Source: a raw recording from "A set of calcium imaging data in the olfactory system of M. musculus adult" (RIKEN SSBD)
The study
In vivo two-photon GCaMP imaging (variant not recorded) of the adult mouse olfactory system, from sensory neurons to mitral/tufted cells. The collection compares activity under different nasal airflows (natural breathing, artificial sniffing, continuous flow) and during odors at several dilutions.

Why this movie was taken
It is one trial of a benzaldehyde 1:10000 series (odor and dilution inferred from the file label) with periodic airflow, one artificial sniff per 0.6 s (inferred); a continuous-airflow recording is its counterpart. Structures are mitral/tufted cell dendrites in olfactory bulb glomeruli (inferred). Both panels show the same 509 x 24 µm strip, 0.66 µm per pixel, enlarged 3x. Top: GCaMP fluorescence in gray, fixed contrast, lightly smoothed. Bottom: dF/F against the 41-46 s mean, 4 µm blur, detector offset not subtracted: black no change, red +30%, yellow +80%, white +150% or more, blue -25%, cyan -50%. 188 frames, 0.106 s apart, each the mean of 3 scans, cover 41.0-60.8 s of a 315 s recording. Odor onset is not recorded; about 48 s (first of six presentations) is inferred from other sampled trials. No motion or bleaching correction, so drift can appear as colour.

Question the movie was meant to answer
Does fluorescence along the strip change with the sniff cycle or around the inferred odor time, and if so where, when and in which direction?

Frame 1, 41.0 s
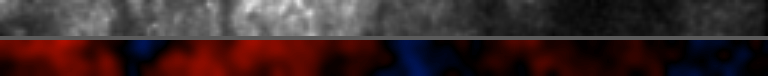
The strip crosses the glomerular layer of the olfactory bulb, where axons of sensory neurons expressing the same odorant receptor converge and release glutamate onto the apical tufts of mitral and tufted cells. The GCaMP here is probably in those tufts, so its fluorescence reports calcium entering through synaptic receptors and voltage-gated channels as the cells depolarise, shaped by periglomerular and short-axon cell inhibition. In other work, airflow alone can drive this pathway, because many sensory neurons respond to pressure as well as odor. The experiment asks whether each 0.6 s artificial sniff paces calcium, and whether dilute benzaldehyde, expected near 48 s, then recruits or suppresses particular glomeruli.

Now, presumably before odor, the tufts are not uniformly at rest. Bright, finely textured neuropil patches separated by darker gaps, probably neighbouring glomeruli, sit roughly 10-20% above their own 41-46 s mean, while a gap between them and a band beyond the brightest patch are slightly below it. The dimmer neuropil farther along stays near its mean. The patchiness suggests glomerulus-specific activity, perhaps a sniff-driven peak, but one frame cannot separate that from slow spontaneous fluctuation or tissue drift, which could produce such paired rises and falls at patch edges.

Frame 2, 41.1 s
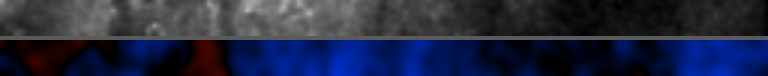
The tufts lose most of their apparent calcium excess in a single 0.1 s step. The brightest patch goes from about 10% above its mean to about 12% below it, and the dim neuropil at the far end falls by roughly half as much. Only a narrow strip beside the brightest patch and part of the first patch stay slightly raised.

This could be the falling phase of a sniff response, with sensory input ended, calcium being pumped out and GCaMP releasing it. A fall shared by several presumed glomeruli suits a common airflow drive. It is fast, but fast GCaMPs halve in roughly 140-280 ms in mouse visual cortex (PMC10060165), and the variant here is unknown, so speed alone does not rule calcium out. The fine puncta and a small ring-like profile keep their places, so sideways movement is negligible; a small depth shift with pulse or breathing remains possible. Recurrence every 0.6 s would favour sniff pacing, though airflow-locked movement could repeat too.

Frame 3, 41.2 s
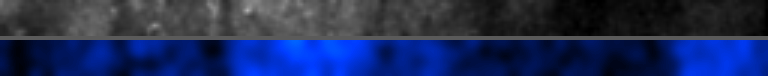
Calcium in the tufts appears to keep falling, unevenly along the strip. The brightest presumed glomerulus drops from about 12% to 23% below its mean, and the far-end neuropil reaches about 20% below. The dim neuropil between them stays much closer to its mean, while the narrow strip that was still raised has now slipped slightly below. Such regional differences argue against a uniform loss of signal.

The ring-like profile and a bright punctum beside the brightest patch stay in place, so sideways movement is small. A decline spread over at least 0.2 s fits sensory input waning between sniffs, with calcium extrusion and GCaMP unbinding, and perhaps periglomerular inhibition. The fine bright texture within the brightest patch has softened, as expected if individual dendrites lose calcium, although a shift in depth could contribute. A rebound in these same patches within a few frames would support a sniff cycle, but would not exclude airflow-locked motion.

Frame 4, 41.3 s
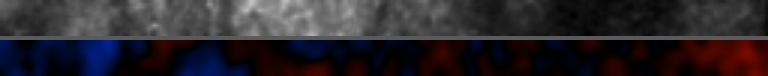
Fluorescence rebounds in the tufts that had fallen most, as expected if a new sniff brings fresh sensory drive. The brightest presumed glomerulus returns from about 23% below its mean to its mean, and the far-end neuropil swings from about 20% below to about 9% above, so the far end is ahead in its rise. The first patch lags: it stays about 5% below its mean, and more on the side nearer the brightest patch.

Sensory neuron glutamate can depolarise tufts and GCaMP can brighten within about 0.1 s, and glomeruli differ in strength or phase, which would explain the staggered return. The ring-like profile and the fine texture around it remain in place while coarse bright texture reappears in the brightest patch. That pattern suits dendrites regaining calcium in the same plane better than a new tissue plane, although one rise cannot exclude a small depth shift. If the sniff paces this rise, the same patches should fall again and rebound near 41.9 s.

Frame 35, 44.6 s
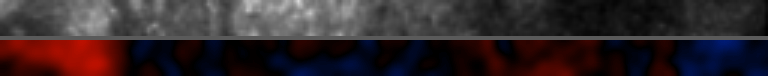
The tufts run through a regular cycle of calcium-like transients before any odor is expected. Since 41.3 s the brightest patch has peaked at about 41.5, 42.1, 42.6, 43.3, 43.9 and 44.5 s, each time roughly 20-40% above its mean, with troughs about 20% below. The far end cycles with it and tends to lead slightly. One transient per 0.6 s is the expected artificial sniff, so airflow probably excites these glomeruli through mechanosensitive sensory neurons, which are known to entrain the bulb (PMC5906445).

The latest cycle is uneven. The first patch, which follows earlier cycles only weakly, rises to about 24% at 44.5 s and is still about 16% up at 44.6 s, when the brightest patch is back at its mean and the far end is slightly below. The narrow strip beside the brightest patch barely joins in. Stronger or longer input to the first patch, perhaps partly spontaneous, could explain this. The ring-like profile and neighbouring texture hold their places over the whole cycle, which favours synaptic drive over movement.

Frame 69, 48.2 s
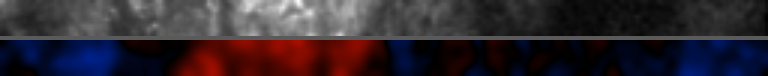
The sniff-paced cycle simply continues around the inferred odor time, with no clear odor response yet. Since the last note the tufts of the brightest presumed glomerulus have peaked every 0.6 s or so, at about 45.0, 45.7, 46.2, 46.8, 47.5 and 48.1 s. The latest transient climbs from about 26% below the mean at 47.8 s to 32% above at 48.1 s and is at 13% by 48.2 s. It is large for this interval, but an earlier one at 42.1 s was slightly larger, so benzaldehyde is not needed to explain it. The rise stops sharply at the patch's borders while the ring-like profile and puncta hold their places, as expected if sensory neuron glutamate depolarises the tufts of one glomerulus.

Other regions keep their own timing. The far end peaks first, at 48.0 s, and is already slightly below its mean. The strip just before the brightest patch peaks later, at 48.2 s. The first patch stays a few percent below its mean, probably because its airflow drive is weak. Glomeruli therefore seem to differ in strength and phase of sniff input.

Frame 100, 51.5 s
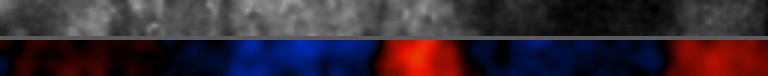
Benzaldehyde has almost certainly arrived and gone since the last note, exciting some glomeruli and suppressing others. Starting at about 49.06 s, the tufts of the neighbour just beyond the brightest patch, and the dim neuropil between it and the far end, leap within 0.1-0.2 s to well over +100%, the neighbour beyond +150%. They peak twice, near 49.2 and 49.8 s, one sniff apart, and decline from about 50.0 s, halving roughly every 0.1 s at the dim end. The first patch joins briefly, reaching about 50% at 49.3 s. Strong glutamate release from benzaldehyde-sensitive neurons fits both size and sharp borders.

Meanwhile the brightest patch misses two peaks, staying 20-35% below its mean from about 48.95 to 50.2 s, and the far end's peaks shrink to near or below its mean. Small dips and rises at the sniff interval persist, so airflow had not stopped. Reduced sensory drive or inhibition from activated glomeruli could silence these tufts. Both cycle again from 50.4 s.

At 51.5 s the neighbour rises about 25% from near its mean, probably a residual sniff-linked response, while the brightest patch is climbing out of an ordinary trough.

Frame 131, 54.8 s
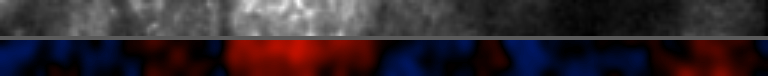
The glomeruli are back to sniff-paced cycling after the odor. Since 51.5 s the brightest patch has peaked at about 51.7, 52.3, 52.9, 53.5, 54.0 and 54.7 s. In the latest cycle its tufts climb from about 25% below their mean at 54.4 s to about 21% above at 54.6 s and 31% at 54.7 s, then ease to about 14% now. The same fine texture brightens in place and the ring-like profile holds still, favouring sensory neuron glutamate over movement, and the fall fits calcium clearance and GCaMP unbinding.

The far end peaks slightly earlier, at 54.6 s, and neuropil just before the brightest patch joins in, while the first patch only recovers to near its mean. Glomeruli probably differ in input strength and phase.

The two odor-excited regions have quietened. The neighbour now rises less than 10% per sniff, so its recruitment was transient, and the dim neuropil beyond it sits about 5% below its pre-odor mean, from after-suppression or perhaps slight bleaching. The brightest patch cycles with about its pre-odor amplitude, so its silencing during odor left no lasting change.

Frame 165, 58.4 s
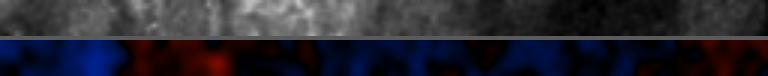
The presumed glomeruli keep cycling with the sniff and hold no lasting odor-evoked state. The brightest patch has peaked once per 0.6 s since 54.8 s, six more times, typically 16-31% above its mean. In the latest transient its tufts rise from about 26% below the mean at 58.0 s to 24% above at 58.2 s, then fall through 16% to near the mean now. The far end rises with them to about 28%, slightly ahead, and neuropil just before the patch joins more weakly. The dim neuropil between, which answered the odor so strongly, changes only by several percent. Shared airflow drive probably explains this, with benzaldehyde receptors giving the dim region its odor response but little mechanical drive.

The first patch moves the opposite way, from slightly raised to about 7% below. Its coupling to the sniff is loose, so a slower spontaneous input of its own could explain this, as could lateral inhibition or a later sniff phase.

Steady pacing, sharp patch borders and a stationary ring-like profile make tissue movement an unlikely main cause.

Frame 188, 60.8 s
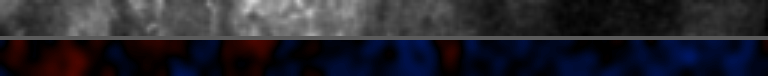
The tufts of the brightest presumed glomerulus complete another sniff-paced transient, so the movie ends in the same rhythm it began with. Since 58.4 s they have peaked at about 58.8, 59.4, 60.0 and 60.6 s. The last climbs from about 25% below the mean at 60.4 s to 8% at 60.5 s and 32% at 60.6 s, eases to about 24%, then returns to the mean at 60.8 s. The far end peaks with them at about 23% and falls sooner, ending slightly below its mean. The sharp border and stationary ring-like profile favour glomerulus-specific glutamate input paced by airflow.

The first patch made its largest rise of this stretch, about 21%, at 60.2 s, just after the brightest patch peaked, and rises about 9% with the latest sniff. Its opposite swing at 58.4 s was therefore not a fixed pattern, weakening lateral inhibition as its explanation.

The latest peak matches those before the odor in size. Benzaldehyde's excitation of the neighbouring and dim neuropil, and its silencing of the brightest patch, were thus transient, with only a slight lowering of the dim neuropil by about 4-6% in the period after the odor.

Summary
Airflow and odor excite sensory neurons, which release glutamate onto mitral/tufted tufts. There GCaMP probably reports the resulting calcium, shaped by local inhibition. Before and after odor, tufts in the brightest presumed glomerulus and at the far end cycle every 0.60 s, about 20% above and below their means, the far end leading by about 40 ms. Other regions follow more weakly, the first patch only loosely. This fits one response per artificial sniff through airflow-sensitive sensory neurons (PMC5906445).

At about 49.0 s the pattern splits. The neighbour beyond the brightest patch jumps past +150%, and the dim neuropil between it and the far end past +100%, in two pulses 0.6 s apart. The first patch rises briefly by about 50%. Meanwhile the brightest patch stays 20-35% below its mean until about 50.2 s, missing two peaks, and the far end's peaks nearly vanish. The odor-excited regions have largely faded by about 50.8 s, and sniff cycling is back from 50.4 s at its earlier size.

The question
Yes on both counts. Fluorescence changes with the sniff cycle, most strongly in the brightest patch and far end, less in the others. Under continuous airflow the same regions show no 0.6 s rhythm, so it depends on the periodic airflow. Fine structure stays in place sideways, so lateral drift is not the cause, though airflow-locked depth movement cannot be fully excluded.

Around the odor time, at 49.0-50.2 s, the direction depends on place: strongly up in the neighbour and dim neuropil, briefly up in the first patch, down in the brightest patch and far end. The continuous-airflow trial excites the same neighbour and dim neuropil at the same time, which supports benzaldehyde as the cause. The peak at 48.1 s belongs to the sniff cycle. Stimulus times are unrecorded, and one presentation per condition limits the conclusion.

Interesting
1. The glomeruli most paced by airflow are silenced while their neighbours respond to odor. Airflow failure is unlikely, because the excited regions pulse and the far end still shows small peaks at the sniff interval. Inhibition from activated glomeruli is possible, but strong lateral inhibition is sparse (PMC6367436), and mitral/tufted suppression has usually been accompanied by reduced glutamate input (PMC8059884). I am confident of the suppression, not its cause. Image glutamate and calcium together, and block GABA receptors.

2. Under continuous airflow the neighbour and dim neuropil still respond, with two pulses, yet the brightest patch and far end show no clear suppression. Odor may therefore remove sniff-paced drive rather than push resting tufts down, with moderate confidence from one trial. The pulsing there suggests that the odor itself may be pulsed. Compare all six presentations with recorded valve times.

3. The first patch couples loosely to the sniff, with large rises at 44.5 and 60.2 s and a swing opposite to the brightest patch at 58.4 s. Slow spontaneous input or variable inhibition could explain this; confidence is low. Average by sniff, and image a calcium-insensitive marker alongside.

